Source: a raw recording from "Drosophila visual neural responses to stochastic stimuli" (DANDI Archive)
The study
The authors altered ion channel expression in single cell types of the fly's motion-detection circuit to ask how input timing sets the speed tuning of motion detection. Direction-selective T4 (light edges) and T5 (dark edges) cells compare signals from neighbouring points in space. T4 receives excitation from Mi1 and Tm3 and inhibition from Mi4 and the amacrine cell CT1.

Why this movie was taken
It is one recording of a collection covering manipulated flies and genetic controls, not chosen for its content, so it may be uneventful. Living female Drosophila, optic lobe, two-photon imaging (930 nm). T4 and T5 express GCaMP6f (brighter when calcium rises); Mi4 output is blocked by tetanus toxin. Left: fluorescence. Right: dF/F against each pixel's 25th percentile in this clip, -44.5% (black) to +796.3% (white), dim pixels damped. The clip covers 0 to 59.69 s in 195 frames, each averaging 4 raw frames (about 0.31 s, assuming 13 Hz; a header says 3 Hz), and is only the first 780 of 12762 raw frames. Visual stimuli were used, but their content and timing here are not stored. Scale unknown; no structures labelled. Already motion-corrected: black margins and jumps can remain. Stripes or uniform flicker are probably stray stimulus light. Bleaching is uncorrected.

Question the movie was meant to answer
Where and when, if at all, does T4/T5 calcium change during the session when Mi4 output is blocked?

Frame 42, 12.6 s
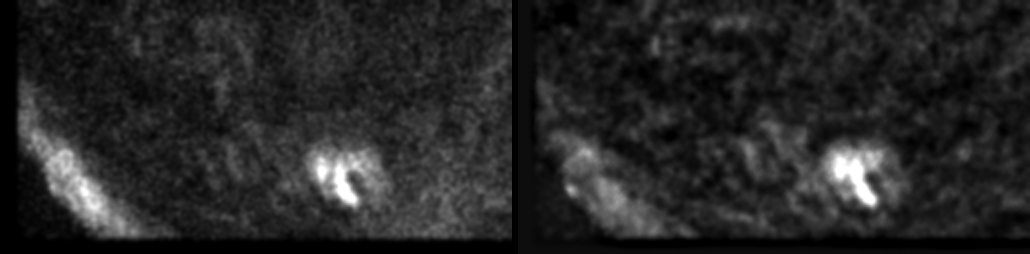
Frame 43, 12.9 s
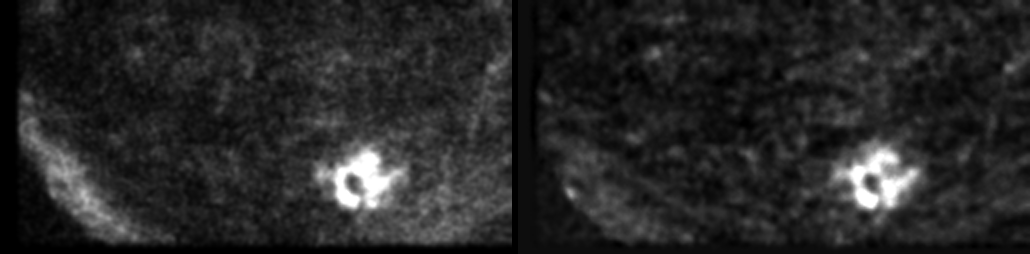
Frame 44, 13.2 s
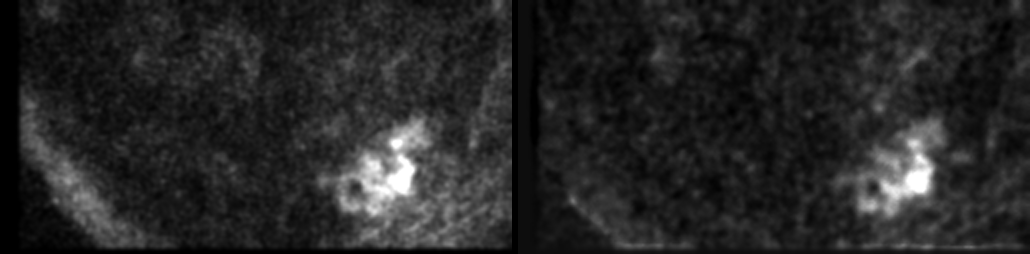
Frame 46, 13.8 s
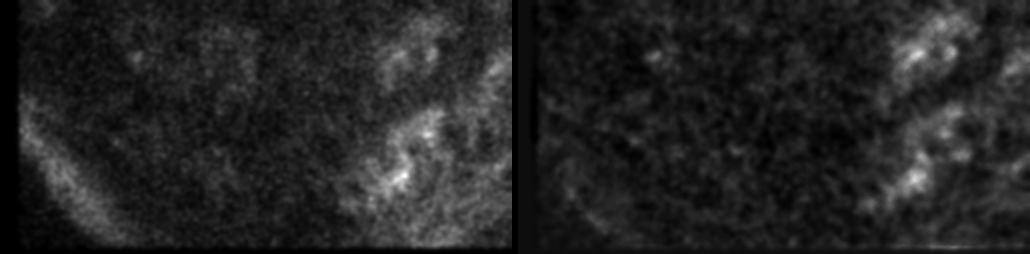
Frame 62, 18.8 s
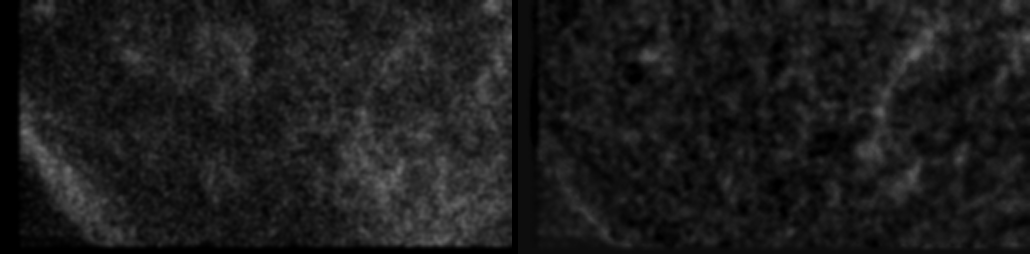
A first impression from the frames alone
The strip left dark by the first wave is filled by the opposite wave, with a forward-responsive group on each side. Frames: at 13.5 to 13.8 s two groups are lit together with a dim strip between them. At 34.5 s, during the reverse pass, the brightest elongated profile lies about where that dim strip was. The pattern is closer to a sandwich than to two strips: forward, reverse, forward. Established: lobula plate layers 1 to 4 prefer front-to-back, back-to-front, upward and downward motion. Inference: the two main strips could be layers 1 and 2, and the farther forward group a vertical-motion layer that is partly driven by an edge not perpendicular to its preferred axis, or that has lost selectivity without Mi4. The upper far patch lit at 13.8 s also overlaps patches at 25.5 s and 33.8 to 34.2 s, so some tissue responds to both directions. That local overlap is where a selectivity defect would show.

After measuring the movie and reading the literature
Opposite sweeps light neighbouring layers; outer group is mixed
In two fly tissues with blocked Mi4 cells, two opposite sweeps light neighbouring strips of motion-detector endings in turn, and a third group further out answers to both sweeps.

What could not be tested comes first. No vertical sweep was identified, each sweep occurs once, and the three recordings without Mi4 toxin do not show mirrored timing. Claims below are limited to three toxin recordings from probably two tissues, since rec_15982294 matches the main movie's tissue (correlation 0.81).

Drosophila T4 and T5 axons fill four stacked lobula plate layers, each preferring one direction: front-to-back, back-to-front, up and down. The first reader saw a strip left dark by one wave and lit by an opposite one, with a forward group on each side.

The strip pair is real. The inner strip gave 822 units in the first wave and 181 in the second; the middle strip gave 173 and 714. In the main movie 97% of inner pixels prefer the first wave and 95-100% of middle pixels the second. Shifting one map by 6 pixels changes neither sign. Peak frames of the two waves sum to 158, r = -0.83, as expected if something crosses one position both ways. The other two toxin recordings show mirrored timing too (r = -0.79 and -0.35).

A weaker pair of sweeps follows, so the 25.5 s event is forward and not evidence of two-direction tissue. This pair is less clean: one middle region reverses its preference (246 forward, 104 reverse).

The outer group is mixed. It answers 313 forward and 248 reverse. Its core leans forward in this movie (65% of pixels, median index 0.30), but is near zero in the same tissue's other recording (0.06), and the outer group leans reverse in the second tissue (-0.21). Blur from the middle strip, and taking maxima over time, may add to the mixed appearance. The fair description is forward, reverse, both.

Whether the toxin matters is open. The Mi4 control's outer region gives 27 and 30, but much of its forward signal precedes the wave and its timing is not mirrored. I no longer count it as ruling out a toxin effect.

The best explanation (about 85% for these recordings) is ordinary layer anatomy, with two oppositely tuned horizontal layers; that the outer group is a vertical-motion layer is an inference (about 55%). PMC5582866 already gives this order, PMC5047565 shows off-axis recruitment of layers, and PMC13211874 shows selectivity loss after blocking other inhibitory cells. New at most is that the strips persist with Mi4 blocked, and the source paper could not be opened to check that. Up and down edges, many repeats and matched control planes would settle it.

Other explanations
1. Mi4 block causes the mixed outer response: about 10%. For: present in 3 of 3 toxin recordings (2 tissues). Against: the control's outer ROI gives 27 vs 30. That counter-evidence is weak: before its E1 peak the ROI already sits at 14-18, so the added forward response is only about 9, its reverse transient is at frame 109, and the control's timing is not mirrored. So the rival is open, not refuted.
2. Outer group is truly forward-tuned in this movie: about 20%. For: core 65% forward and 2% reverse; both forward sweeps exceed their partners (351 vs 302, 205 vs 122). Against: same-tissue rec_15982294 core has median DI 0.06 with 73% of pixels between; rec_15982409 gives -0.21 with 54% reverse.
3. Blur or out-of-plane light from the middle strip adds to the outer reverse signal: about 35% as a contributor. For: the reverse response falls from 912 at y 44 to 246 at y 24. Against: the outer ROI peaks at frame 112, the middle at 113, and in rec_15982409 outer exceeds middle (108 vs 64).
4. Motion artefact makes the strips: under 3%.
5. Contrast polarity (T4 versus T5) rather than direction: about 5%. Most ROIs keep their preference in the second pair, but the x 185-210 middle ROI reverses it (246 vs 104).

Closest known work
Nearest: PMC5582866 (opened, passages) states the layer order front-to-back, back-to-front, up, down, citing Maisak et al. 2013. Same: neighbouring layers with opposite preferences. Differs: no Mi4 block.
PMC7069908 (opened, passages): review of the same four-layer map. Differs: no Mi4 block.
PMC5047565 (opened, passages): diagonal gratings recruit parts of two cardinal layers. Same idea of off-axis recruitment; differs in stimulus and in intact synapses.
PMC13211874 (opened, passages): blocking C2/C3 raises null-direction responses in T4/T5 of every layer. Same kind of selectivity loss; differs in the blocked cells.
Left as new: only that the strip pair persists with Mi4 output blocked in these 2 tissues. The source paper could not be checked for this.

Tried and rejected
Unregistered vs registered maps give the same strips. Shifts of +/-6 px do not reverse inner or middle strips. Frames 76-86 as a reverse response: rejected. rec_15982294 as an independent fly: rejected. Using the Mi4 control to rule out a toxin effect, as in my first draft: withdrawn, because its signals are partly sustained, several peaks fell at the edge of the window (frames 121-122), and timing is not mirrored. Mirrored timing in the other two non-toxin movies: not found. Raw-data handling: averaging 4 frames (0.31 s) limits timing to about one frame and blurs fast order, but cannot create alternating strips; taking maxima over time and smoothing can pull selectivity towards zero in dim regions, so could exaggerate the mixed outer response; the 780 of 12762-frame excerpt leaves one trial per sweep.

